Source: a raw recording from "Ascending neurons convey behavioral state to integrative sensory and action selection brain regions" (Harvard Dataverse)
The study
A screen of ascending neurons, which project from the ventral nerve cord to the brain in adult Drosophila. Axons were imaged by two-photon microscopy while the tethered fly behaved on a spherical treadmill.

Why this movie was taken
There is one such video for each of 50 driver lines; lines label different neurons and are not controls for each other. Top: grey side camera, fly facing right, scale unknown. Bottom: simultaneous cross-section of axons in the neck connective of an adult female, SS29579 split-Gal4 > OpGCaMP6f, tdTomato. Cyan is OpGCaMP6f (calcium), red is tdTomato (activity-independent), whitish is both. White outlines and magenta numbers are the authors' ROI marks and can hide axons. About 0.21 µm/pixel horizontally; vertical scale unknown. 300 frames at 30 frames/s, 0-9.97 s; the two-photon image updates only about 4.3 times/s. No CO2 puff is recorded in this excerpt. It is seconds 114-124 of a compressed 150 s composite, picked automatically from fluorescence traces. Speckle is noise and may mask small changes; black or warped margins are probably padding or motion correction.

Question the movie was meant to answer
Does fluorescence in these axons change over time, and does any change relate to what the fly is doing?

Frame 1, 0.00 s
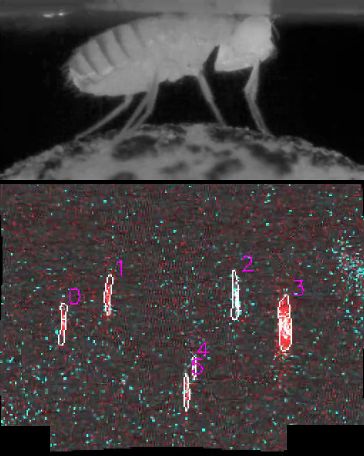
Ascending neurons have cell bodies in the ventral nerve cord, the fly's leg and body motor centre, and send axons through the neck connective to the brain. There they can report what the body is doing, such as walking, resting or grooming, so that the brain can interpret sensation and choose actions in context. Here the SS29579 neurons carry OpGCaMP6f, which brightens when spiking lets calcium into the axon, and tdTomato, which marks the axon regardless of activity. The movie asks whether calcium in these axons follows the fly's behaviour. The indicator lags and outlasts spiking, so it cannot resolve single spikes.

At this moment the fly appears to be standing, with its visible legs extended to the ball and the forelegs not raised to the head, though one frame cannot exclude slow stepping. Six axonal regions are outlined: two on each side and two near the midline. The lateral ones (0 with 3, 1 with 2) are probably left-right counterparts. Regions 0, 1 and 3 are mostly tdTomato, with some overlapping OpGCaMP6f in 3, whereas region 2 has relatively more OpGCaMP6f. That could mean higher calcium in axon 2, or simply uneven expression or focus; only change over time can separate these.

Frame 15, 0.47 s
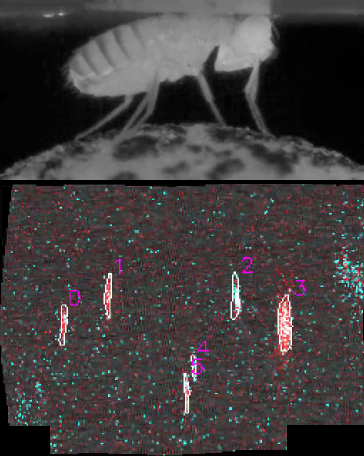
The fly is resting: its feet hold the same positions and the ball's pattern does not turn beneath them, which makes the slow stepping left open earlier unlikely over this half second. Standing still is not neural silence, because leg motor neurons probably keep firing to hold the posture, and ascending neurons could in principle carry a steady report of that state.

None of the six axons shows a clear calcium change. Axon 2 keeps its higher OpGCaMP6f relative to tdTomato, while 0, 1 and 3 remain mostly tdTomato; the small differences within their outlines are no larger than the speckle, and only about three two-photon images cover this interval. The persistence of axon 2's signal argues against a brief burst that was already fading, but tonic firing, higher resting calcium and uneven expression all remain possible. This stretch therefore serves as a short resting baseline for comparison if the fly moves.

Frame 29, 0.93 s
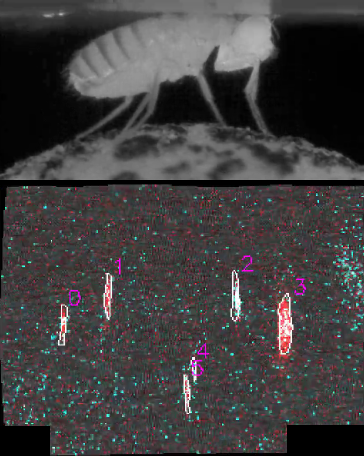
The fly keeps resting, with its feet planted and the ball still, and none of the six axons shows a calcium change that outlasts the flicker between images. A small patch of OpGCaMP6f overlapping tdTomato in axon 0 disappears and then returns across three successive two-photon images. With no movement to accompany it, this is more likely noise or a slight focal shift than a burst of spikes.

Axon 2 still has relatively high OpGCaMP6f after almost a second of stillness. GCaMP6f-type signals usually fade over hundreds of milliseconds once spiking stops, so calcium left over from a movement before the excerpt is now a weaker explanation. Steady firing, higher resting calcium or uneven expression remain possible. The quiet is compatible with neurons that respond to movement, but rest alone cannot show what they encode.

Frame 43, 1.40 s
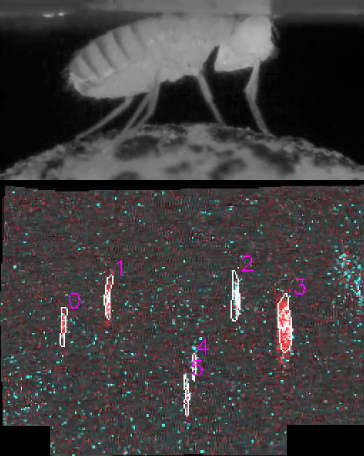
The fly is still resting, its feet fixed on the same parts of an unmoving ball, and none of the six axons shows a calcium rise that stands out from the flicker. The patch of OpGCaMP6f overlap in axon 0 is gone in both new two-photon images. Axon 1 shows slightly more overlap than before, but the change is small, falls within the speckle and has no movement to accompany it. Such small, unmatched fluctuations in thin axons are better explained by photon noise or slight focal shifts than by spiking.

Axon 2 keeps its OpGCaMP6f-rich signal and its presumed counterpart, axon 1, stays mostly tdTomato, so the left-right difference has now lasted about 1.4 s of rest. Because both sides share the same quiet posture, uneven expression or focus is a plausible cause, although one-sided steady firing cannot be excluded. Only a change in behaviour could show whether any of these axons is tuned to movement.

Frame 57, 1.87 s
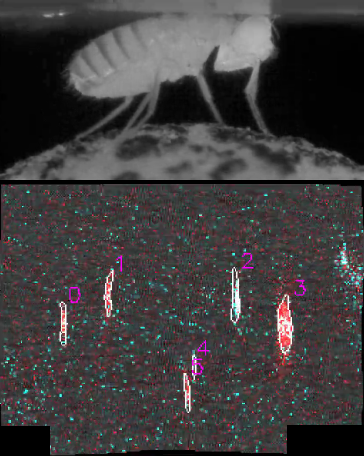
The fly keeps its resting posture, with feet planted and the ball still, and none of the six axons shows a calcium change that stands out from noise. The slight OpGCaMP6f overlap in axon 1 persists in the first of two new two-photon images, then is reduced in the second, leaving the axon mostly tdTomato. That brief fluctuation, without any visible movement, gives no good evidence of a spike burst.

Axon 2 remains OpGCaMP6f-rich and axon 3 strongly tdTomato. An unoutlined patch of OpGCaMP6f beyond axon 3, at the lateral edge, looks more compact and whiter in the latest image. Because the margins and outlines also shift there, tissue displacement or focus is a likelier explanation than activity, and its identity is unknown. The resting baseline now extends to almost 1.9 s, still without a behavioural change to test the axons' tuning.

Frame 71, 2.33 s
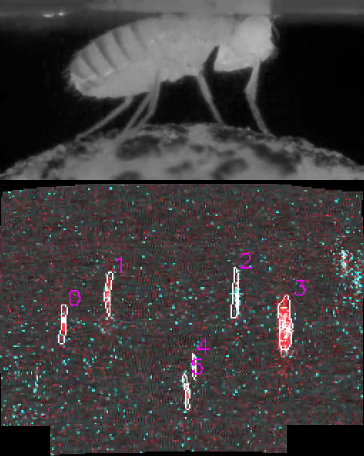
The fly is still resting, with its feet planted and the ball unmoving, and no axon shows a sustained calcium rise. A compact patch of OpGCaMP6f overlapping tdTomato returns in axon 0 in the newer of two two-photon images, much like the one that flickered there around 0.9 s. A brief spike burst cannot be ruled out from one image, but the outlines and margins shift at the same time, so noise or a change in which part of the thin axon is sampled is more likely.

Axon 2 keeps its OpGCaMP6f-rich signal through this shift. The unoutlined lateral patch beyond axon 3 is looser and more mixed with tdTomato again, which favours the earlier reading of displacement or focus over activity. After 2.3 s of rest, nothing yet links any axon to behaviour.

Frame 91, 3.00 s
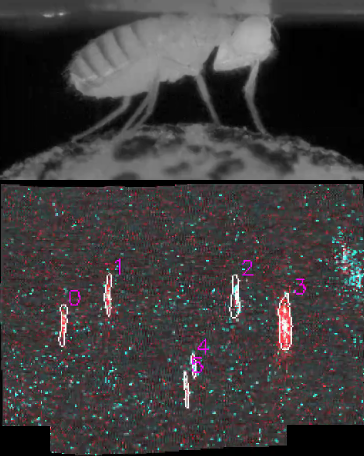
The fly makes its first visible movement of the excerpt, a small postural shift rather than a step. The visible feet stay planted but move slightly rearward together with the ball's pattern, while the body stays in place. Leg muscles probably swung the legs back a little against the ball, although a passive drift of the ball carrying the legs is also possible.

This is a weak test of tuning, and no axon answers with a clear, lasting calcium rise. Axon 2's OpGCaMP6f forms a longer streak along one edge of its outline for one two-photon image, then is shorter and mixed with more tdTomato in the next. A brief response to the shift cannot be excluded, but the off-centre signal and shifting margins make tissue displacement at least as likely. Axon 0 loses its whitish patch, again without lasting change. Beyond axon 3, the unoutlined patch becomes denser in OpGCaMP6f, but it lies at the shifting edge and remains ambiguous.

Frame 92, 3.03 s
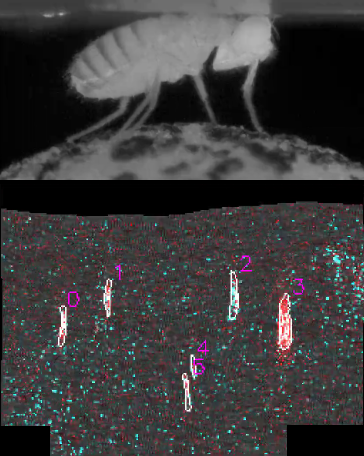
The fly's rearward leg shift continues and now looks more like an active push. In a single video frame (about 33 ms), the visible front, middle and hind feet all slide further back with the ball's pattern while the body stays in place. No foot lifts, so this is a shared stance-like push in the direction of forward walking, not yet a step.

The newly displayed two-photon image is strongly displaced vertically and its margin warped. The connective probably moved as body or neck muscles contracted, which would favour active effort over the passive ball drift left open earlier.

No axon shows a convincing calcium rise. Axon 2 keeps OpGCaMP6f mixed with tdTomato, axon 3 loses its whitish centre, and the unoutlined lateral patch becomes more scattered. With this much displacement, the losses probably reflect resampled tissue. The indicator's lag also means that spikes fired during the push may not show yet, so the next images are the better test.

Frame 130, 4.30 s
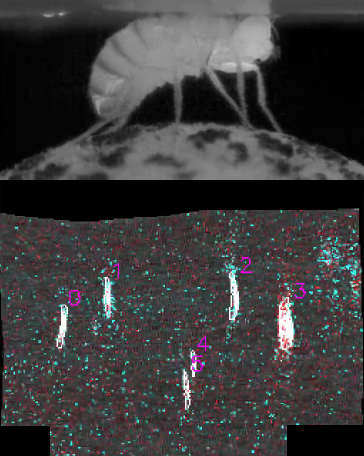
The fly has gone from the initial push into vigorous stepping that mostly turns it on the spot, and its ascending axons become active with it. From about 3.2 s the near face of the ball moves toward the head, so the fly turns toward the camera side with a little forward walking; from about 3.84 s that face runs rearward and the turn reverses. The near face moves faster than the rim, as expected when a ball spins about a vertical axis. The abdomen curls ventrally from about 3.1 s, relaxes slightly near 3.8 s and is tightly flexed from about 4.1 s.

OpGCaMP6f rises first in axons 1 and 3, in the image displayed from about 3.27 s, and clearly in axons 0 and 2 by 3.74 s. Axon 3 changes most, from mostly tdTomato to nearly uniform overlap, with a slight retreat at the end. Regions 4 and 5 show no clear change. Because OpGCaMP6f is added on both sides and persists through several displaced images while axon 3's tdTomato holds steady, tissue shift alone is a poor explanation.

The rise follows movement onset by about 0.3 s, but indicator lag and slow sampling hide the true order of spiking. It spans both turn directions and occurs on both sides, so turn direction alone is an unlikely cause. Leg feedback, a copy of motor commands and abdominal bending all remain possible.

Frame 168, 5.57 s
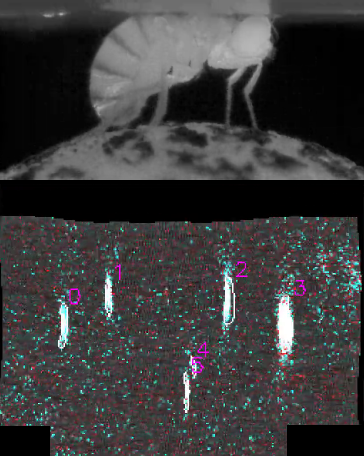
The fly keeps stepping and turning the same way until about 4.9 s, with a foreleg swinging forward off the ball near 4.7 s and a hind leg stretched out behind the curled abdomen at about 4.6 and 4.8 s. It then pauses from about 4.9 to 5.4 s with feet and ball nearly fixed. A hind leg kicks out again at 5.4-5.5 s, and stepping resumes with the near face of the ball moving toward the head, so the turn has reversed by 5.57 s. The abdomen stays flexed throughout.

The pause is the first partial test separating stepping from posture, and the axons do not return to baseline. Axon 3's slight retreat at 4.3 s reverses: its overlap of OpGCaMP6f with tdTomato is nearly complete by 4.7 s and holds through the pause. Axon 0 is at its brightest during the pause, whereas axon 1 peaks near 4.5 s and then loses roughly 40% of its OpGCaMP6f gain while staying clearly raised. Axon 2 stays raised too. Region 5 may gain a little OpGCaMP6f; region 4 is too thin to judge.

This favours a signal of an aroused or postural state, perhaps the bent abdomen, over one locked to each step. Slow calcium decay, isometric leg force and saturated display could also hide a drop in firing during so short a pause.

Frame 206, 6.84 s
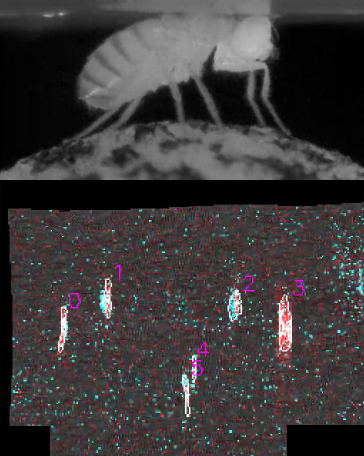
The fly steps vigorously and turns fast on the spot while its abdomen unbends, and the axons' calcium falls even though the legs keep moving. The near face of the ball runs toward the head until about 6.85 s, so this turn, toward the camera side, is opposite to the one before the pause. Forelegs repeatedly reach forward off the ball, and the abdomen goes from tightly curled at 5.57 s to largely extended by about 6.4 s.

Axon 3 is still almost fully overlapped by OpGCaMP6f at 5.77 s, then loses it unevenly, with a dip near 6.3 s and a partial recovery at 6.5 s, and is mostly tdTomato by 6.84 s. Axons 0 and 2 also dim, while axon 1 falls more slowly and still holds some OpGCaMP6f. Axon 3 keeps its tdTomato, so a real calcium drop explains this better than loss of focus; regions 4 and 5 remain too thin to judge.

High calcium during the earlier pause and falling calcium during stepping argue against a simple walking signal. The decline follows abdominal extension with a lag compatible with indicator decay, which supports a link to abdominal bending. The reversed turn is a rival explanation, although calcium first rose during an earlier, weaker turn in this same direction. Adapting firing, fading arousal or a difference in leg force also remain possible.

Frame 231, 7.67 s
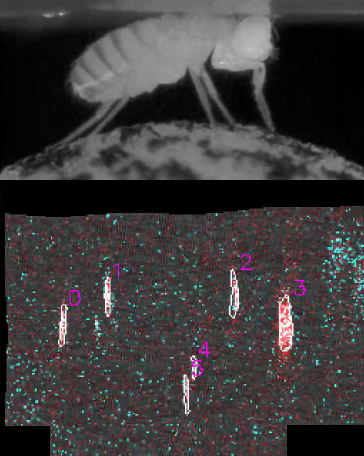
The fly makes its last steps and stops. A middle leg swings forward at about 6.85-6.9 s; then, with the other legs planted, a foreleg reaches ahead of the head and is back beside its partner by about 7.1 s. After that, feet and ball stay nearly fixed. The abdomen finishes extending by about 7.3 s and holds there.

The axons' calcium settles lower, though not smoothly. Axon 3 briefly regains a little OpGCaMP6f overlap around 7.0-7.4 s, and axon 0 brightens for one image, before axon 3 is mostly tdTomato again. Axons 1 and 2 lose most of their OpGCaMP6f patches by about 7.5 s. The rebound is already present in the image displayed as the foreleg lifts, too early to answer that reach; it could follow the last steps or reflect a resampled section. A faint OpGCaMP6f streak between axons 0 and 1 is of unknown origin.

This pause with the abdomen extended shows low calcium, whereas the earlier one with it flexed showed high calcium. The contrast supports a link to abdominal bending, but fading arousal, the opposite direction of the preceding turn and the longer time since the bout began still fit.

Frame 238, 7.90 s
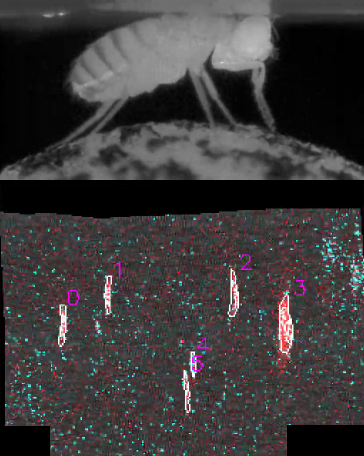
The fly holds still with its abdomen extended, and its ascending axons stay in the low-calcium state they reached after the bout. Feet and ball barely move. The interval adds only one new two-photon image, in which axon 3 remains mostly tdTomato with speckled OpGCaMP6f overlap, so its brief rebound around 7.0-7.4 s does not return. The small OpGCaMP6f fringes of axons 1 and 2 shrink further, which fits indicator decay after firing has dropped, although the outlines shift too.

Axon 2 now shows more tdTomato relative to OpGCaMP6f than in the opening rest. Most of this comes from added tdTomato, with OpGCaMP6f back near or slightly below its resting level. Because tdTomato does not follow activity, a different sampled section explains the change better than a lower firing rate, so it says little about what axon 2's earlier signal meant. The streak between axons 0 and 1 is shorter and now includes some tdTomato, so it may be a labelled process, but one noisy image cannot settle that.

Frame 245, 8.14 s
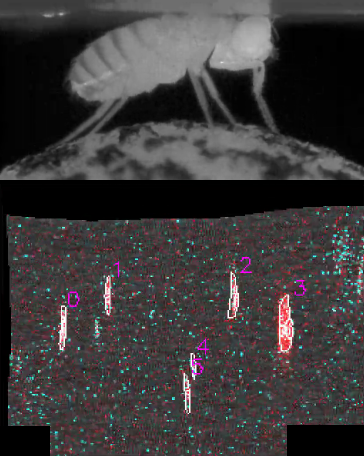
The fly briefly lifts a foreleg, reaches forward and brings it back, without resuming walking. The foot leaves the ball by 8.00 s, is extended ahead of the head at 8.07-8.10 s and has returned close to its starting position by 8.14 s. The other legs stay planted, the ball does not turn and the abdomen stays extended, so this is probably an isolated reach or postural adjustment driven by that leg's motor circuits.

The only new two-photon image is already displayed at 7.94 s, before the lift is visible, and it remains unchanged through the reach. It shows axon 3 still mostly tdTomato, with patchy OpGCaMP6f overlap, and axons 0-2 without a clear rise. It therefore extends the low-calcium period but cannot test a response to the reach; with indicator lag, the next images must do that. The streak between axons 0 and 1 persists in the same relative place, making a labelled process more likely than noise.

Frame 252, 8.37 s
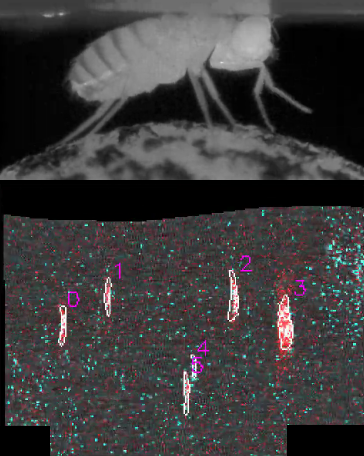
The fly repeats its isolated foreleg reach about 0.3 s after the first. The forelegs stay together on the ball until 8.27 s, then one lifts by 8.30 s and stretches ahead of the head by 8.34-8.37 s. The other legs stay planted, the ball still and the abdomen extended, so foreleg motor circuits are probably acting without the full walking pattern. Searching for a foothold is possible, but the purpose is unclear.

Axon 3 regains some OpGCaMP6f overlap in the only new two-photon image, displayed from 8.17 s, while axons 0-2 show no clear rise. This image follows the first reach but precedes the second, so it can bear only on the first. A small calcium response is possible, but tdTomato also spreads beyond axon 3 and the lateral patch broadens, making tissue movement at least as likely. The streak between axons 0 and 1 is no longer distinct, which weakens my reading of it as a labelled process, although it may have left focus.

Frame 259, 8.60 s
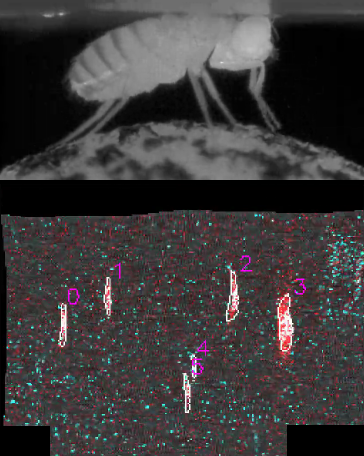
The fly ends its second foreleg reach and seems to begin a third, so the reaches now look like a slow rhythm in foreleg motor circuits rather than isolated adjustments. The raised leg drops and is back beside its partner by 8.44 s. The forelegs stay together until 8.57 s, and one foot starts to separate at 8.60 s, about 0.3 s after the previous lift. The other legs, ball and abdomen hold still, so the full walking pattern is not engaged. Repeated searching or tapping is possible.

The single new two-photon image, displayed from 8.40 s, gives the first reach a few hundred milliseconds to register, but barely tests the second. Axon 3 keeps OpGCaMP6f overlap in its core with mostly tdTomato at its ends, no further rise, and axons 0-2 show no clear increase. The tdTomato spread around axon 3 has shrunk, which favours tissue movement for the earlier spread. Foreleg movement alone therefore has not reproduced the strong response of the bout with the flexed abdomen.

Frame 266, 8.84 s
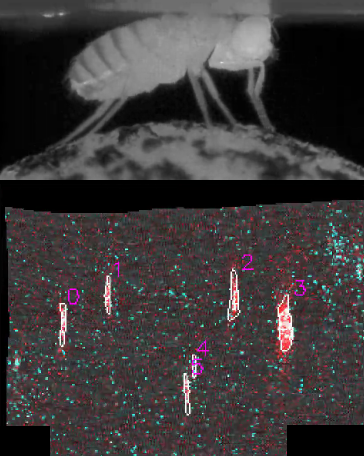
The fly completes a third foreleg reach, confirming that foreleg motor circuits are producing a slow rhythm while the full walking pattern stays off. The leg lifts at about 8.60 s, stretches forward by 8.67 s and is back beside its partner by 8.74 s, after which the forelegs stay together. Lifts at about 8.0, 8.3 and 8.6 s give roughly three reaches per second, each a quick out-and-back movement. The planted legs and ball hold still and the abdomen stays extended. The purpose, perhaps searching or tapping, remains unclear.

The one new two-photon image, displayed from 8.64 s, comes about 0.3 s after the second reach and so tests it better than the last image did. Axon 3 keeps patchy OpGCaMP6f overlap without a further rise, axon 2 loses a little overlap, and axons 0 and 1 show no clear increase. Repeated reaches therefore do not build up calcium visibly, which weakens foreleg movement alone as the main drive, although small responses could hide in the noise. The third reach is still untested.

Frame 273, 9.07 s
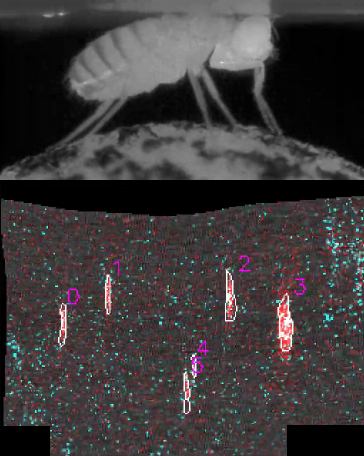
The fly pauses its foreleg rhythm a little longer, then begins a fourth, smaller movement. The forelegs stay together until at least 8.94 s. By 9.00 s a foreleg has moved forward, with the feet slightly apart through 9.04 s. By 9.07 s they are close again but ahead of their earlier position, so this may be a forward replacement of the foot or a reach still in progress. The gap since the last lift is nearer 0.4 s than 0.3 s, making the rhythm less regular than it looked. The planted legs and ball hold still and the abdomen stays extended, so walking remains off.

The one new two-photon image, displayed from 8.87 s, comes almost 0.3 s after the third lift and finally tests that reach. Axon 3 keeps patchy OpGCaMP6f overlap amid tdTomato, and axons 0-2 show no clear rise. Three reaches have now passed without the strong response of the earlier bout. The lateral patch spreads as the tissue margin warps, so displacement is the likelier cause there. The newest movement is not yet tested.

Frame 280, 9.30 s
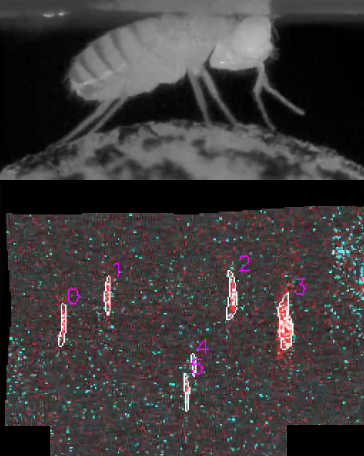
The fly's foreleg circuits produce another full reach while the other legs keep holding the body still. The forelegs stay close together through 9.24 s, so the small fourth movement had already finished near the ball and was not a longer reach in progress. One foreleg then lifts abruptly between 9.24 and 9.27 s and is stretched ahead of the head by 9.30 s. This comes about 0.3 s after the previous movement began, so the rhythm continues with variable size. Its purpose is still unclear.

The only new two-photon image, displayed from 9.10 s, follows the fourth movement by about 0.1 s, too soon to test it well, and precedes the fifth lift. Axon 3 keeps patchy OpGCaMP6f overlap, perhaps slightly less than before, and axons 0-2 show no clear rise. The low-calcium state therefore persists alongside intermittent foreleg movement and an extended abdomen. The lateral patch becomes more compact as the tissue margin straightens, supporting displacement.

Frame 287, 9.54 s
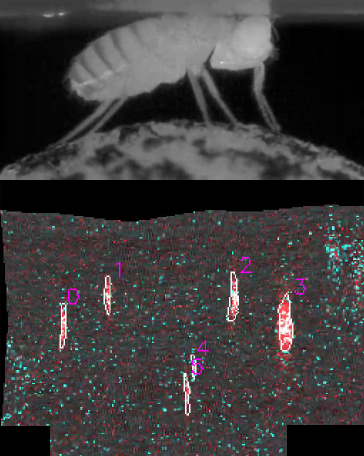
The fly finishes its fifth foreleg reach and puts the leg back, while the other legs keep holding the body still. The foreleg stays extended ahead of the head through 9.34 s, is dropping by 9.37 s and is beside its partner by 9.40 s, so the whole out-and-back again takes under 0.2 s. Both forelegs then stay together through 9.54 s, with the ball still and abdomen extended. Foreleg motor circuits thus still act alone, without walking.

The single new two-photon image, displayed from 9.34 s, follows the small fourth movement by about 0.3 s but the fifth lift by less than 0.1 s. Axon 3 gains some OpGCaMP6f overlap in its core and axon 2 a little, while axons 0 and 1 show no clear rise. A small calcium response is possible, but the tissue margin warps in the same image, so a different sampled section could explain it. The gain stays well short of the nearly complete overlap during abdominal flexion.

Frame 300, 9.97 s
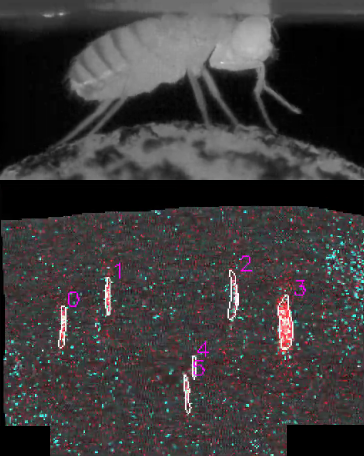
The fly's foreleg circuits make a sixth reach and start a seventh, while the planted legs, still ball and extended abdomen show that walking remains off. The forelegs are together at 9.60 s, one is stretched ahead of the head by 9.67 s, both are together again by 9.84 s and one is extended again at 9.97 s, so the rhythm of roughly three per second continues, still without a clear purpose.

The first of two new two-photon images, about 0.3 s after the fifth lift, tests that reach: axon 3 keeps its OpGCaMP6f-overlapped core, then is mostly tdTomato with speckled overlap in the next. Axon 2 has a pale edge streak there, but axons 0 and 1 show no clear rise. The streak between axons 0 and 1 returns faintly in both images, making a labelled process plausible again.

Across this excerpt, the strong calcium rise accompanied the turning bout with the flexed abdomen, not foreleg reaching. One bout cannot separate abdominal bending from arousal, leg force or the reversal of turn direction that came as the abdomen unbent.

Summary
Ascending neurons carry signals from the ventral nerve cord, which runs the legs and abdomen, to the brain. In the SS29579 axons, OpGCaMP6f reports calcium with a lag, and tdTomato marks the axon regardless of activity. The fly rested until about 2.95 s, with no clear sustained calcium change. It shifted its legs rearward around 3.0 s, then curled its abdomen and stepped, mostly turning on the spot: first toward the camera side, then from about 3.84 s away from it. Calcium rose in axons 1 and 3 by about 3.3 s and in axons 0 and 2 by about 3.7 s, most strongly in axon 3. It stayed high through a pause at 4.9-5.4 s with the abdomen still flexed. The fly then turned fast toward the camera side as its abdomen unbent (about 5.6-6.4 s), and calcium fell although stepping continued to about 6.85 s. After a brief rebound in axon 3, calcium was low by about 7.5 s. After one foreleg reach at 7.0 s, the fly made repeated reaches from 8.0 s over planted legs, with only small, ambiguous calcium changes. The neurons probably report a bout-related body state, perhaps abdominal posture, rather than each leg movement.

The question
The movie answers partly. Fluorescence does change: OpGCaMP6f overlap with tdTomato is limited in axon 3 at 0.00-3.03 s, nearly complete around 4.7-5.77 s and mostly lost by 6.84 s. The change is present on both sides, persists across displaced images and leaves axon 3's tdTomato steady, so tissue movement alone is unlikely. It is related in time to behaviour, accompanying the turning bout with the flexed abdomen; it is weak at rest and during foreleg reaching (8.60, 9.97 s). What it encodes is unresolved: one bout cannot separate abdominal bending from arousal, leg force, turn direction or motor commands, and sampling is slow. Regions 4 and 5 are too thin to judge.

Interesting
1. Axonal calcium outlasts stepping while the abdomen is flexed, then falls during stepping as it extends. The neurons may carry abdominal feedback or a copy of its motor command. The turn also reverses between these phases; calcium first rose in a weaker turn of the same direction as the one in which it fell, so turn direction alone fits poorly. Confidence is moderate to low. Test by comparing spontaneous bends with imposed bends in a resting fly, and by regressing calcium on abdominal angle, ball rotation and leg motion over many bouts.

2. The forelegs reach about three times per second while the other legs hold the body. This could be searching for a foothold, run by foreleg circuits without the walking pattern. The rhythm is clear; its purpose is uncertain. Test by offering a surface within reach and tracking the joints.

3. Axon 3 changes most, axon 1 rises early and starts to decline before the pause, and axon 0 rises later and peaks in the pause. The axons may differ in tuning or adapt, but expression, display saturation and sampled section could explain this; confidence is low. Axon 2's lower ratio of OpGCaMP6f to tdTomato after the bout comes mostly from added tdTomato, so it points to a different sampled section. Test with faster volumetric imaging, tdTomato-normalised traces and single-neuron labelling.

